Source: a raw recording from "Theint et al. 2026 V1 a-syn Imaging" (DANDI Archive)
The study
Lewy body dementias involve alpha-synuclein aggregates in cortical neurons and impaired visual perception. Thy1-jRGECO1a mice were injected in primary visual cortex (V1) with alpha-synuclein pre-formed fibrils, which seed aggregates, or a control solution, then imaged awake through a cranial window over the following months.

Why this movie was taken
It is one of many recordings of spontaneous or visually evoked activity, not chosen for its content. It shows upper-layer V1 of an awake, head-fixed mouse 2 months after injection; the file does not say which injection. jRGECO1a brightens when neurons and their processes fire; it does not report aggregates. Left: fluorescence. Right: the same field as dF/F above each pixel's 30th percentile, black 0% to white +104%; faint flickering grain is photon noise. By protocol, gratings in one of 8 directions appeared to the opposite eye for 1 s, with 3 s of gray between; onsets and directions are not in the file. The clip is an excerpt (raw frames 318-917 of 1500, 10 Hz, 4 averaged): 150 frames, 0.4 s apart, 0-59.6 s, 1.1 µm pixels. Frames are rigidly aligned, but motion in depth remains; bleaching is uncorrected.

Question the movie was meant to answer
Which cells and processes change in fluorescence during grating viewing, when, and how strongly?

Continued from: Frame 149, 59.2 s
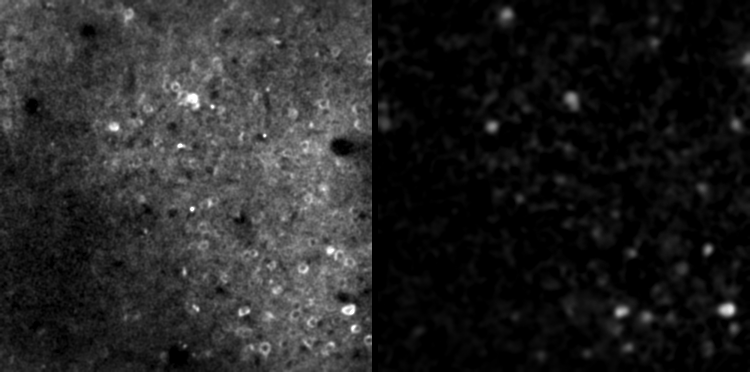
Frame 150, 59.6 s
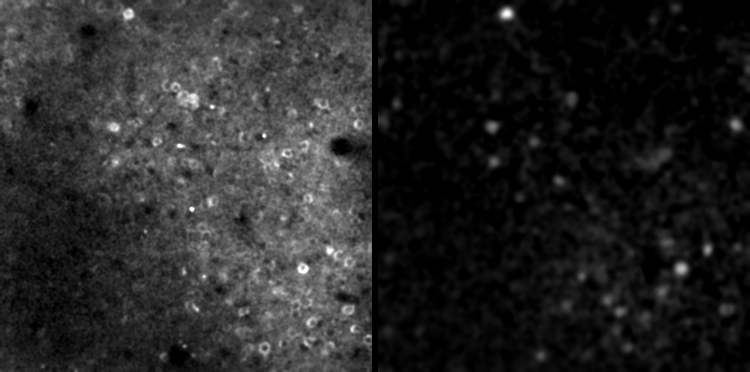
Activity passes to other V1 pyramidal neurons once more as the clip ends. One cell-rich-region soma, a faint signal at 59.2 s, becomes strongly calcium-loaded, and a distant soma at the field's edge nearly doubles its rise. Both hold their positions and also brighten in raw fluorescence, so they probably fired new spike bursts. A smaller soma near the first stays steadily raised, fitting continued spiking.

The brightest cell at 59.2 s, deep in the cell-rich region, keeps about a quarter of its rise after 0.4 s, and another bright soma there dims sharply. That is the pace at which jRGECO1a clears in Thy1 mice once spiking stops [PMC6181368], and the resting structure gives no sign of a shift in depth, so a short burst has simply ended.

Neuropil recovers only faintly and mainly in the cell-rich region. By the 4 s count this moment is gray, more than two seconds after the last grating, so these bursts are probably spontaneous. They show that cells keep exchanging activity between visual responses.

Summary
Upper-layer V1 pyramidal neurons fire sparsely, and each burst admits calcium that brightens jRGECO1a until extrusion pumps clear it. Over 60 s, small groups of somata took turns over neuropil, the unresolved dendrites and axons, that rose and fell more broadly. Abrupt volleys recurred every 4 s, including 4.4, 8.4, 16.4, 20.4, 24.4, 28.4, 40.4, 48.4 and 56.4 s, several with thin processes that were probably dendrites loaded by back-propagating spikes. The groups active at 0.4, 4.4, 8.4, 12.4, 16.4, 20.4 and 24.4 s each returned 32 s later, one full pass through 8 directions, so they are very probably grating responses. Neuropil usually peaked as a grating came on and sank to troughs 1-2 s later, as at 2.0, 10.0, 18.0, 41.6 and 54.0 s. Other firing fell between gratings, including a strong volley at 46.4 s and the bursts at 59.6 s. Falls within one 0.4 s frame fit the fast decay of jRGECO1a in Thy1 mice [PMC6181368]. Rings, capillary and steady puncta stayed in place through the troughs, so these were mainly real drops in activity; only a slow drift was detectable.

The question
Largely answered. Onsets are not in the file, but repeats at 32 s place gratings at about 0.2 s and every 4 s after. In the first second or so after onset the activity patterns of paired passes correlate at about 0.4, against at most 0.2 at other multiples of 4 s. Between 40 and 100% of the responding sites recur (about 10% for mismatched gratings). Somata change most, a few reaching or passing the +104% top of the scale; neuropil swings only about 6% above to 4% below its local average. Responses begin within about 0.4 s of onset and mostly fade within a second of their end. Two recordings without gratings show no such repeat. Which direction each grating had, and any effect of alpha-synuclein, cannot be judged without stimulus labels and injection identity.

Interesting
1. Some neurons answer several gratings. One soma fires at 8.4, 16.4, 28.4, 40.4 and 48.4 s, while another, near the field's edge, answers mainly the 20.4 and 52.4 s grating. Upper-layer V1 therefore probably mixes broad and narrow tuning here. Fairly sure of the repeats, less of the tuning, with two passes. Test by averaging all 1500 frames by direction.

2. Neuropil rises before many gratings, peaks near onset and undershoots afterward. Anticipation of a fixed rhythm, recovery from suppression or arousal could explain the early rise; inhibition or adaptation could explain the undershoot. Moderately sure of the pattern, which also appears in two other grating recordings. Test with jittered gray intervals and pupil tracking.

3. The same dendrite-like processes brighten with the same somata on both passes (16.4 and 48.4 s; 24.4 and 56.4 s). Visually evoked bursts may invade dendrites reliably, potentially enabling plasticity. Fairly sure. Test with fast multi-plane imaging of sparsely labelled cells, comparing fibril-injected and control mice.

